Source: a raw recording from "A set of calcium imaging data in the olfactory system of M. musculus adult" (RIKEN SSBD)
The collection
Two-photon GCaMP imaging in living adult mice of olfactory sensory neurons (OSNs; cell bodies in the nasal epithelium, axon terminals in the olfactory bulb) and of mitral/tufted cell dendrites in glomeruli. Nasal airflow is controlled; series vary airflow rate, odor, odor dilution, and periodic versus continuous flow. Each movie is one trial.

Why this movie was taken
It is one trial (field anterior1, trial 3) of the airflow-rate series, at rate 200 (probably mL/min). It shows OSN axon terminals in bulb glomeruli; GCaMP variant and mouse line are not given. Both panels show the same 509 x 509 µm field (1.99 µm per pixel). Left: gray fluorescence, fixed contrast, lightly smoothed. Right: dF/F against the mean of 0-9 s: black no change, red +12%, yellow +32%, white +60% or more, blue -10%, cyan -20%. It has 104 frames, 0.429 s apart, 0.0-44.2 s of a 45 s recording. Airflow onset was not recorded; about 13 s is inferred from sampled trials; no end time is given. Frames are 3-frame running means, without motion or bleaching correction; sniffs are not resolved, and flicker or banding may be aliasing.

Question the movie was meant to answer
Does nasal airflow at this rate change calcium signals in OSN terminals, and if so where and when?

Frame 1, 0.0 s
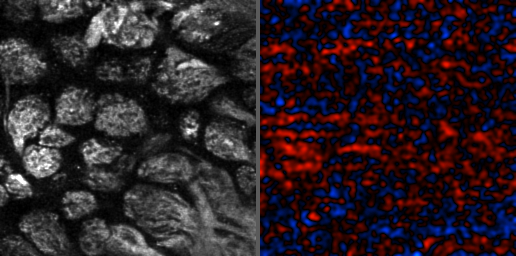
Olfactory sensory neurons send their axons from the nasal epithelium into the bulb, where they end in glomeruli, the rounded neuropil islands seen here, many roughly 60-110 µm across. GCaMP fills the axons, so each island's mottled texture is packed terminals and fascicles. The dark gaps probably hold unlabelled periglomerular cells and glia, and the streaming fibres beside the large glomeruli look like nerve-layer bundles entering them.

In mice generally, the axons in a glomerulus come from neurons expressing the same odorant receptor, so each glomerulus reports one receptor type. Spikes open presynaptic calcium channels, calcium drives glutamate release onto mitral, tufted and periglomerular cells, and GABA and dopamine feedback can restrain that entry. Many of these neurons also respond to mechanical stimulation through the cAMP cascade used for odors, so airflow alone might excite some glomeruli. This trial tests that.

The terminals are now at rest, before the inferred onset. Their uneven brightness probably reflects GCaMP level, axon density and focal depth as well as resting calcium, so bright glomeruli are not necessarily active. The weak dF/F changes of both signs form specks and bands that cross glomeruli and gaps alike, fitting noise, slight motion or aliased breathing better than receptor-specific calcium entry; no glomerulus stands out as a unit.

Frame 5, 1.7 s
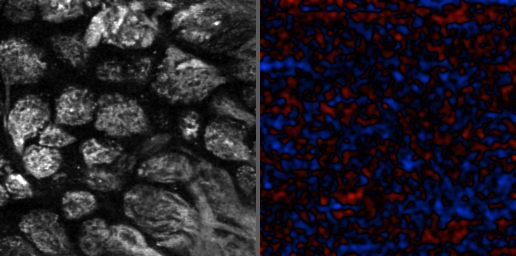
The sensory terminals remain at rest, with no receptor-specific glomerulus switching on before the inferred airflow onset. The mild excess over baseline seen at the start, strongest in bands across the middle glomeruli and a patch around the small, bright ones at one side, fades within about a second. By 1.7 s weak changes of both signs are scattered across the field, with decreases slightly commoner.

A fall in terminal calcium could contribute to this, since these neurons fire spontaneously and, in breathing mice, often follow respiration. But the fading bands run through glomeruli and the gaps between them alike, so small tissue movement, aliased breathing or early bleaching is likelier than coordinated closing of presynaptic calcium channels. The glomeruli and their fibre bundles hold their outlines, so any movement is small. This flicker sets the standard for a real response: a sustained rise filling one glomerulus and stopping at its border.

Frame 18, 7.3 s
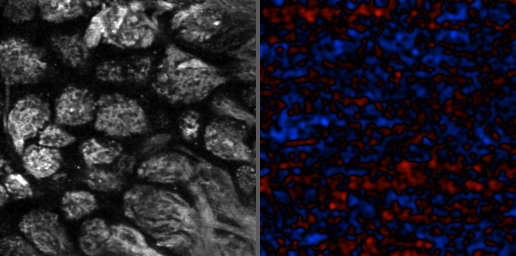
The sensory terminals stay at rest before the inferred airflow onset: no glomerulus raises its calcium and holds it. The bands of weak increase and decrease reshuffle within about a second. At 7.3 s one increase runs across lower glomeruli, the gaps between them and the nerve-layer bundles alike, while a decrease covers part of a bright glomerulus near one edge and spills past it. Axons of different receptor types would not be expected to change together along such bands, so this is probably aliased breathing or slight movement plus noise. These frames also belong to the baseline, so changes of both signs are expected.

One possible exception is a small glomerulus at the field's edge, where a ring-like rise appears at 6.4 s and is gone by 7.3 s. Spontaneous firing could cause a brief calcium rise there, but a small shift of its border could too, so I would not count it as a response. Glomerular outlines and fibre bundles otherwise look unchanged.

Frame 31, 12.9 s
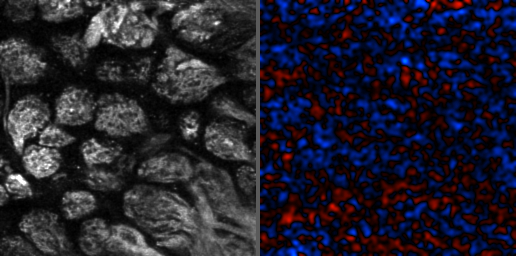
The sensory terminals are still at rest as the inferred airflow onset approaches, and no glomerulus has started a sustained calcium rise by 12.9 s. From about 9 s these frames no longer contribute to their own baseline. Even so, changes stay weak and of both signs, with decreases somewhat commoner in the upper half and increases in the lower, so any bleaching or resting drift is small.

One small glomerulus at the lower edge shows a patchy rise around 10.3-11.2 s that breaks up by 12.0 s. Spontaneous spiking could briefly raise its presynaptic calcium, but flicker explains it equally well. Beside the triangular glomerulus, a decrease paired with an increase lasts from 12.0 to 12.9 s; this lies mostly in the dim gap, so it is more likely slight movement or noise over a low baseline than terminal calcium entry.

If flow is only now arriving, receptor cascade, spike and GCaMP delays could still hide a response.

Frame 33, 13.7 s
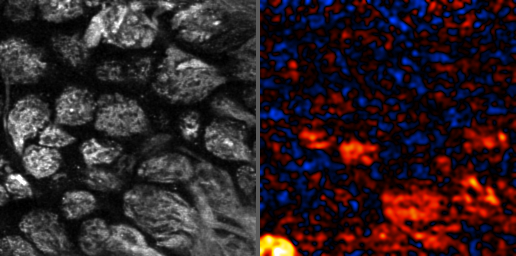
Sensory axons of several receptor types are now loading their terminals with calcium, the first change here to meet the standard for a real response. The dim glomerulus in the lower corner leads, clearly raised at 13.3 s, then past 30% over more than half its visible area and near 60% in its core by 13.7 s. The large, striated glomerulus starts faintly, then fills to its border. Two small neighbouring glomeruli and part of one near the opposite edge follow, with a weaker rise of about 7% in a bright glomerulus at the lower edge. The round and mid-field glomeruli and most of the upper half stay within flicker, and outlines hold, so movement is an unlikely cause.

The timing fits the inferred airflow onset. Flow probably drives the cAMP cascade in these neurons, and their spikes open presynaptic calcium channels; residual odor in the airstream could do the same. Patchy rises along fibres beside the large glomerulus may be calcium in active axons. Frame averaging and line-by-line scanning blur sub-second order, so the corner's lead may not mean its neurons fired first.

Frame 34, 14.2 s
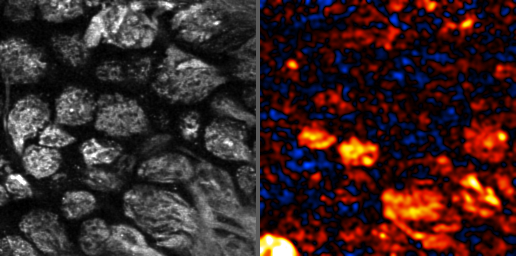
Calcium keeps building in the first sensory terminals to respond, and weaker channels now join them. The corner glomerulus is above 50% over about half of its visible area and past 60% in its core, the two small neighbours pass 30% in places, and the striated glomerulus rises throughout. The glomerulus near the opposite edge, only partly raised before, now responds across most of its area, with a hot spot at its rim. A small glomerulus at the field's opposite edge begins to rise, and the bright one at the lower edge reaches about 9%. The round and mid-field glomeruli show no clear rise, fitting selective receptor input rather than a general brightening.

Continued spiking probably adds presynaptic calcium faster than it is cleared, though GCaMP kinetics and frame averaging would also stretch a quick rise. Beside the striated glomerulus, the strengthening streaks run along the fibre direction with quieter strips between them. They may be active axon bundles among silent ones, or a glomerulus partly hidden by nerve layer. Small spots in three upper glomeruli and at the upper border have climbed to about 10-20%, beyond flicker, though they need to persist before I rely on them.

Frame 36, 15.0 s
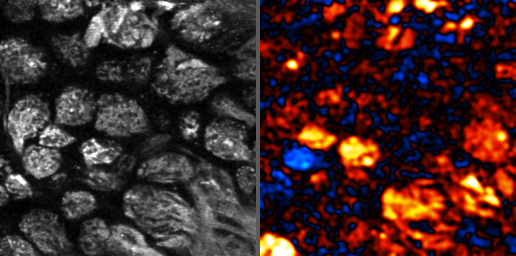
Calcium now falls in one receptor channel while it stays high in its neighbour. A round, bright glomerulus drops to about 10% below baseline, filling its outline by 15.0 s, while the small glomerulus touching it stays close to its peak. Decreases this opposed and confined argue against bleaching or general movement. Its terminals were probably firing tonically at rest, and flow may have reduced that firing, perhaps by diluting ambient odor. GABA or dopamine released by local interneurons could also be restraining presynaptic calcium entry. Bright glomeruli at the nearby edge dip more weakly.

The two small responders and the corner glomerulus peak at about 14.6 s and then level off or ease slightly, suggesting that entry and clearance are nearing balance. The small glomerulus at the field's opposite edge is still filling, past 10%.

The upper spots I called tentative have persisted and grown, many to 15-35%, so they now look like real responses. One stays confined to a small part of its glomerulus, perhaps a subset of its axons or a bundle crossing it; another glomerulus responds on both sides of a quieter diagonal strip.

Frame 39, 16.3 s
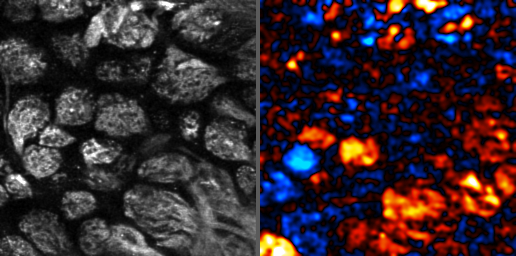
Two opposite processes now run together in the sensory terminals: calcium keeps falling in the suppressed glomerulus, while several excited ones start to decline. The round glomerulus deepens steadily to about 15-20% below baseline, as expected if reduced firing leaves clearance and slow GCaMP unbinding to run on. Bright glomeruli at the nearby edge fall further. A larger oval glomerulus below reverses: it had risen about 5% with the first responders, then falls below baseline by 15.9 s, as if brief excitation gave way to inhibition or reduced firing.

The small responder touching the suppressed glomerulus loses about half its rise, and the glomerulus near the opposite edge turns patchy. The other small responder and the striated glomerulus ease less, while the small glomerulus at the field's edge holds. Such unequal decay suggests receptor-cascade adaptation or presynaptic inhibition, differing by channel, though a weak general downward drift may contribute; an end of flow cannot be excluded.

Decreases of about 10-15% now flank the upper spots, developing with the same lag as in the round glomerulus. Because outlines there are barely displaced, excited and suppressed axon groups packed side by side explain these pairs better than tissue movement, though local tilt or depth change cannot be ruled out.

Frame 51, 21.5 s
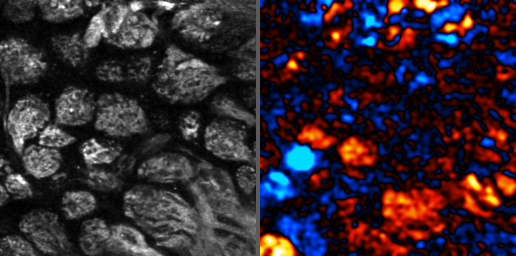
The sensory terminals have moved from a fast onset into a slow, sustained phase, with suppression strengthening in a second channel as excitation eases. The round glomerulus reaches about 20% below baseline throughout by 18.0 s and stays there, at the display's limit, so any further fall is hidden. One bright glomerulus at the nearby edge follows seconds later, passing 20% in part, while the large oval one holds at about 5-10%. Bright neighbours that do not fall make bleaching an unlikely cause.

The corner glomerulus and the stronger small responder ease and then hold most of what remains, and the glomerulus near the opposite edge fades to patches. The responder touching the suppressed glomerulus, the striated glomerulus and the small one at the field's edge also hold much of their rise. Calcium from a brief burst should largely have cleared by now, so spiking probably continues under partial adaptation or presynaptic inhibition, making an early end of flow less likely.

The upper paired rises and falls stay almost fixed. The same pattern recurs in another trial of this field at a higher flow rate, and it is too strong for the tiny displacement of outlines here. It therefore probably reflects neighbouring excited and suppressed axon groups rather than a chance tissue shift; flow-locked local movement is the remaining alternative.

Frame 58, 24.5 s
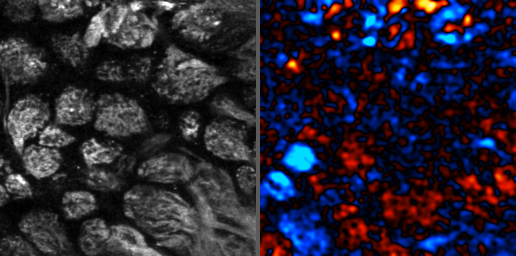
The excited sensory terminals now lose calcium together, as expected if airflow has stopped and their receptor drive has ended. The corner glomerulus, both small responders and the striated glomerulus hold much of their rise until about 23.2 s, then drop almost in step to patchy remnants near or below 10% by 24.5 s. Adaptation earlier eased these channels at different rates, so a shared, abrupt fall points to a common cause, probably flow offset about 10 s after onset. Once spiking slows, calcium clearance and GCaMP unbinding would set the decay. The small glomerulus at the field's opposite edge is an exception, still near 11%, so its terminals stay loaded longer.

The suppressed channels do not rebound: the round glomerulus and its edge neighbour stay near or beyond 20% below baseline, and the large oval one deepens slightly. A thin band in the glomerulus near the opposite edge also sinks below baseline. Tonic firing may recover slowly, or interneuron inhibition may outlast the flow.

The streaks beside the striated glomerulus fade with the responders, supporting real axonal calcium. Most upper rises weaken too, some to about half, while the decreases beside them hold, much as the larger excited and suppressed glomeruli do.

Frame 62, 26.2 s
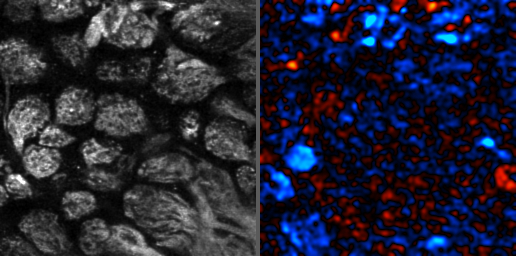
The excited terminals finish returning to rest, and the most strongly suppressed channel begins to recover. The striated glomerulus loses its outline between 24.5 and 24.9 s, and by 25.3 s the other main responders are down to flicker. Clearance of their residual calcium within about a second or two supports an end of flow and argues against lingering receptor drive. The glomerulus near the opposite edge undershoots, with a band approaching 20% below baseline, so some of its axons may be suppressed once excitation no longer masks them.

The round glomerulus stays near 20% below baseline until about 25.3 s, then eases by 26.2 s, and its edge neighbour weakens too. This qualifies my last note: these channels do recover, but with a lag. Returning tonic firing, or release from GABA or dopamine inhibition, could restore calcium entry. The large oval one stays about 10% below.

The small glomerulus at the field's opposite edge keeps a rise of about 8%, now patchy or ring-like. This is the slow tail of its airflow response rather than a new event; persistent spiking or slow calcium clearance could sustain it. In the upper field, rises fade while several decreases persist, repeating the fast decay and slow recovery of the larger channels.

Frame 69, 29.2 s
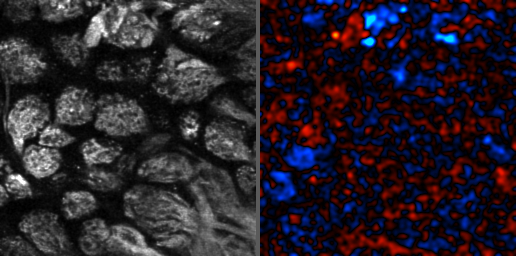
Tonic calcium is slowly returning to the suppressed sensory terminals while the main excited channels stay at rest. The round glomerulus recovers from roughly 15% below baseline to under 10% over three seconds, still filling its outline, and its edge neighbour recovers alongside it. The large oval one, least suppressed, breaks up into flicker by about 28.3 s. This is much slower than the excited terminals' decline, so GCaMP kinetics alone are unlikely to set the pace. Probably spontaneous firing is resuming gradually, or GABA or dopamine inhibition of presynaptic calcium channels is wearing off; the movie cannot separate these.

The small glomerulus at the field's opposite edge turns patchy but still averages about 6% above baseline, so its airflow response has a long tail. The small responder touching the round glomerulus shows a weak rise at 28.8-29.2 s, too close to flicker to call renewed firing.

In the upper glomeruli, several decreases stay nearly unchanged while others recover alongside the round glomerulus, so recovery differs between neighbouring axon groups. A rise appears from 27.0 s beside one lasting decrease; a small local movement could contribute there.

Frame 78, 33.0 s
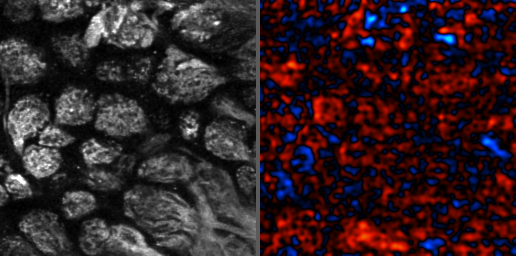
The suppressed sensory terminals keep regaining calcium, slowly and incompletely. The edge neighbour shrinks from a filled patch to a crescent and then fragments, while the round glomerulus wavers within a few percent below baseline, refilling slightly to about 5% at 31.8 s before opening into a broken ring by 33.0 s. About nine seconds after the probable flow offset, this fits spontaneous firing gradually returning or interneuron inhibition wearing off.

A small glomerulus at the lower edge, weakly raised during flow, fills with a rise from 30.5 s that lasts to 33.0 s and merges with one along its bright neighbour. Late spontaneous or rebound firing could load these terminals. But increases also become commoner across glomeruli and gaps, so slight movement or a shared brightness change probably contributes. The small glomerulus at the opposite edge sags to about 4%, so its long tail is nearly spent.

The small responder touching the round glomerulus holds its weak rise until about 31 s, then loses some of it. That persistence makes brief renewed firing more plausible than I allowed, though still unproven.

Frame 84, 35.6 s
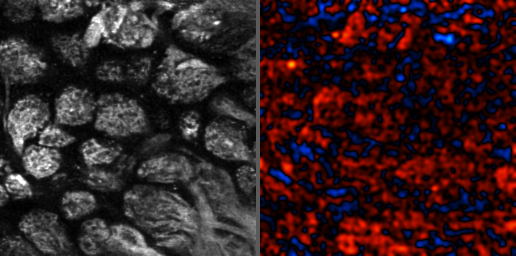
Tonic calcium is nearly back in the suppressed sensory terminals, about 11-12 s after the probable flow offset. The round glomerulus keeps a broken ring of decrease until 34.8 s, then retains only a patch toward its upper rim by 35.6 s. Its edge neighbour thins to a streak, with a rise beside it at the end, so slight movement may explain that remnant. Returning spontaneous firing or fading presynaptic inhibition still fits, but weak increases now spread over glomeruli, gaps and nerve-layer bundles, and this shared drift could make recovery look more complete than it is.

Against that background, the small lower glomerulus keeps its rise while its bright neighbour's rise weakens. A round mid-field glomerulus holds a weaker rise across much of its outline. The small glomerulus at the opposite edge, which had sagged to about 4%, climbs again to about 9% from 33.9 s, more than the shared drift. Late spontaneous firing could load these terminals, but a small focus change would also brighten some glomeruli more than others. The main excited responders show no clear renewed activation.

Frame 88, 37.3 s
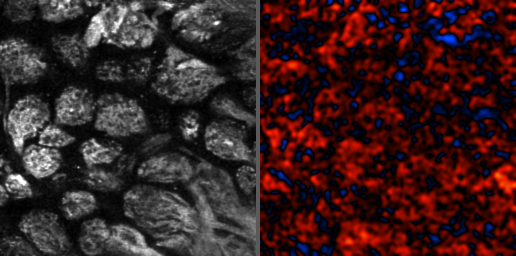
Tonic calcium is now back to about baseline in the most suppressed sensory terminals, roughly 13 s after the probable flow offset. The patch of decrease at the round glomerulus's upper rim shrinks by 36.0 s and is little more than flicker from 36.5 s, while its edge neighbour keeps only a thin streak. Resumed spontaneous firing or spent interneuron inhibition still fits, but weak increases keep spreading across glomeruli, gaps and nerve-layer bundles. That shared drift makes the exact end of recovery uncertain.

The small responder touching the round glomerulus keeps a weak rise of about 5-7%, and another small glomerulus nearby turns weakly positive by 37.3 s together with the dim neuropil below it. These patches cross borders and lack the onset's steep, confined rise, so renewed receptor drive is unlikely. The small glomerulus at the opposite edge, raised to some degree since airflow onset, strengthens to about 11%, and the lower one stays raised. Late spontaneous firing there remains possible, although the first rise spills past its border.

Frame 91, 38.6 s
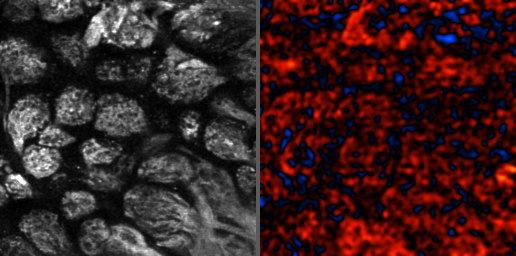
The sensory terminals stay near rest, about 14 s after the probable flow offset, with no renewed airflow-like activation. The small responder touching the round glomerulus loses part of its weak rise by 38.6 s, and its neighbour's rise thins to a broken outline. Neither kept up a calcium load, so brief spontaneous firing or flicker is likelier than returning receptor drive.

The round glomerulus shows a partial decrease toward one side, while a rise forms along its opposite rim. Averaged over the glomerulus, calcium stays near baseline, only about 2% under the surrounding field, so this pairing suggests slight movement or flicker more than terminals of one receptor type changing their firing in opposite directions.

The small glomerulus at the opposite edge and the lower one keep their rises, and one side of a bright upper glomerulus holds a steady patch. Late spontaneous firing remains possible, but weak increases still cross glomeruli and gaps in bands, so a focus or baseline shift could explain much of this.

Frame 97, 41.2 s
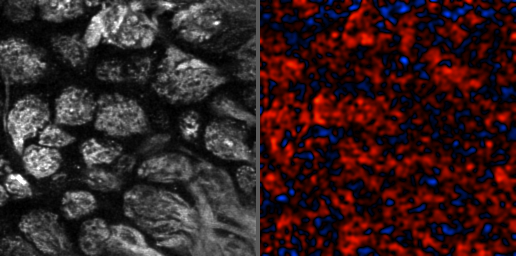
The formerly suppressed sensory terminals stay close to baseline, about 15-17 s after the probable flow offset. The round glomerulus shows a faint decrease across much of its outline at 39.1-39.5 s, breaking up by 39.9 s and leaving only fragments from 40.3 s. Averaged over the glomerulus it is only about 1% below baseline and 3-4% under the surrounding field, scarcely beyond its resting flicker. Unsteady spontaneous firing or intermittent presynaptic inhibition could produce such a dip, but one lasting about a second is not enough to claim either.

The airflow-excited main channels show no sustained reactivation. The small glomerulus at the opposite edge loses part of its rise after 39.5 s, from about 11% to 7%, as subsiding spontaneous firing would allow, and the lower one becomes patchy. From 40.3 s a weak increase forms across two neighbouring mid-field glomeruli, strengthening slightly by 41.2 s. Their axons probably carry different receptors, so shared drift or banding explains this better than renewed receptor drive.

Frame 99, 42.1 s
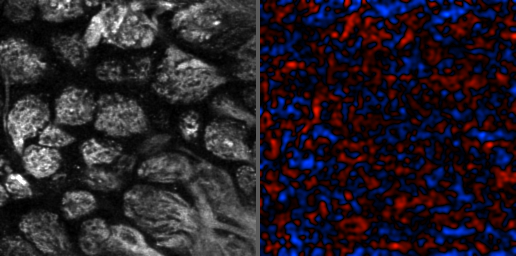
The sensory terminals stay at rest about 18 s after the probable flow offset, and the weak increase that had spread over the field collapses. It thins at 41.6 s and by 42.1 s has given way to mixed changes of both signs. Glomeruli, gaps and nerve-layer bundles lose it together within about a second while fine axon texture keeps its pattern, as a shared change in brightness or aliased breathing would produce, more than a focus shift; terminals of many receptor types would hardly drop their calcium in unison. The mid-field pair fades with it, leaving a streak along one border that looks like slight movement, which supports my doubt about renewed receptor drive.

Against this lower background, a partial decrease of a few percent shows in the round, formerly suppressed glomerulus, close to flicker, so its tonic calcium may be slightly low or unsteady. The small glomeruli at the opposite and lower edges keep patchy or ring-like rises; late spontaneous firing there remains possible but unproven.

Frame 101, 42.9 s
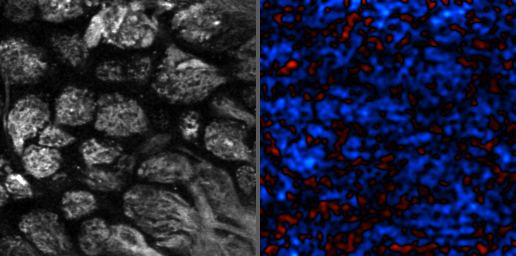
The sensory terminals show no new airflow response about 19 s after the probable flow offset, but the weak baseline across the bulb now swings below rest. Decreases spread at 42.5 s and by 42.9 s cover most glomeruli, the gaps and the nerve-layer bundles, mostly at 10% or less, while the lower corner stays mixed. This is too quick for bleaching and too widespread for many receptor types to lose calcium independently. The fine axon texture keeps its pattern and contrast, so a shared change in brightness, from illumination, blood absorbance or aliased breathing, is likelier than a focus shift, though a shared fall in breathing-driven firing cannot be excluded. At 42.5 s a decrease briefly matches one mid-field glomerulus, then merges into a band crossing its neighbours, so I would not call it suppression.

The round glomerulus again dips somewhat deeper than its surroundings, about 7% against 2%, which keeps unsteady tonic firing plausible there. The small glomeruli at the opposite and lower edges lose most of their rises within this general fall, weakening the case for late spontaneous firing.

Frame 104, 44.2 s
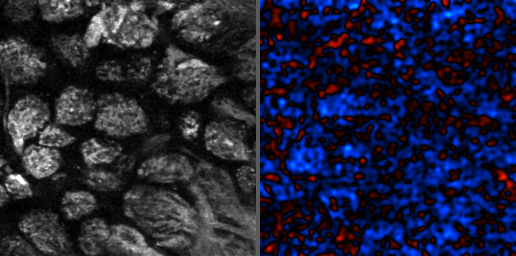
The sensory terminals end the trial near rest, about 20 s after the probable flow offset, with the bulb-wide dip still present. It stays at about 2% below baseline on average to 44.2 s; only the upper field eases slightly toward mixed changes, while weak decreases linger around the striated glomerulus and nearby bundles. So widespread a dip still suits a shared brightness change or aliased breathing better than firing.

The round glomerulus holds about 7-9% below baseline, clearly deeper than its surroundings. This favours tonic calcium slightly low there again, from reduced spontaneous firing or renewed presynaptic inhibition, though general drift may contribute, since it had been near baseline a few seconds earlier. A mid-field glomerulus also keeps a decrease of about 5%, so my 42.9 s dismissal was too quick; whether it is neural stays open. The small glomerulus at the opposite edge is only 2-3% above baseline, too little to call firing.

Airflow at this rate thus probably excited some receptor channels and suppressed others for about 10 s, with suppression, and the rise in one small edge glomerulus, outlasting the main excitation; one trial cannot separate flow from residual odor.

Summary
Olfactory sensory axons converge on glomeruli, in mice generally one receptor type each, and spike-driven presynaptic calcium there triggers transmitter release. Until 12.9 s the terminals showed only flicker. From 13.3 s calcium rose in a subset, the main responders peaking at about 14.6-15.0 s: the corner glomerulus (past 60% in its core), two small neighbours, the striated glomerulus and one near the opposite edge. A small glomerulus at that edge, a bright one at the lower edge and parts of several upper glomeruli responded too, while other bright neighbours stayed quiet. By 15.0 s a round glomerulus fell below baseline, reaching about 20% by 18.0 s; an edge neighbour, parts of upper glomeruli and, after a brief rise, a large oval one also fell. Excitation eased unevenly, as adaptation or presynaptic inhibition could produce, then collapsed almost together from 23.2 to 24.9 s, probably at flow offset. Suppression took about 3-4 s from offset to recover by half and about ten to recover almost fully. The small edge glomerulus also stayed raised long after offset. Late bulb-wide swings crossed glomeruli and gaps with axon texture unchanged, so shared brightness changes or aliased breathing probably explain most of them.

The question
Partly answered. Calcium in sensory terminals clearly changed near the inferred airflow onset, in selected glomeruli and in both directions. The 14.2 s frame shows excitation filling particular glomeruli, absent at 0.0 s; 15.0-21.5 s shows suppression developing; 26.2 s shows the main excitation gone while suppression persists. The main response therefore lasted about 10 s, with a slower return in suppressed channels. Another trial of this field at rate 300 shows largely the same excited and suppressed sites, with onset and offset within about half a second of these and larger rises in most main responders, which supports a shared stimulus. The movie does not establish that flow itself was the cause: onset timing is inferred, offset was deduced from the calcium, residual odor is possible, and each rate was seen in one trial. The upper-field pairs of rise and fall recur in that trial and are not explained by a lateral shift, so they are probably neural, though flow-locked local movement in depth remains possible.

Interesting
1. Suppression fills the round glomerulus while its touching neighbour is excited, and recovers far more slowly than excitation decays. Flow may reduce tonic receptor firing, or GABA or dopamine may restrain presynaptic calcium entry; D2 and GABA-B receptors are known to inhibit olfactory nerve terminals (PMC7304284). I am fairly confident of the decrease, not its cause. Blocking GABA-B and D2 receptors, and imaging somata in the epithelium, would separate these.

2. Excited channels ease at different rates during flow, then fall together. This suggests channel-specific adaptation with continuing spiking until a shared offset; moderately sure. Recorded flow with varied durations should move the shared fall, and repeated trials would show whether each channel's decay is characteristic.

3. A small glomerulus at the opposite edge fills with a rise at flow onset (13% at 15.0 s), keeps about 8% at 26.2 s when the main responders are at rest, and never clearly returns to baseline until the late dip; the rate-300 trial shows a similar tail. Persistent spiking or slow calcium clearance could sustain it; I am fairly confident of the long tail, but less so of its late fluctuations, because the field's border cuts it and movement could contribute. Motion-corrected repeats with a calcium-insensitive reference fluorophore, and a field centred on it, would test this.

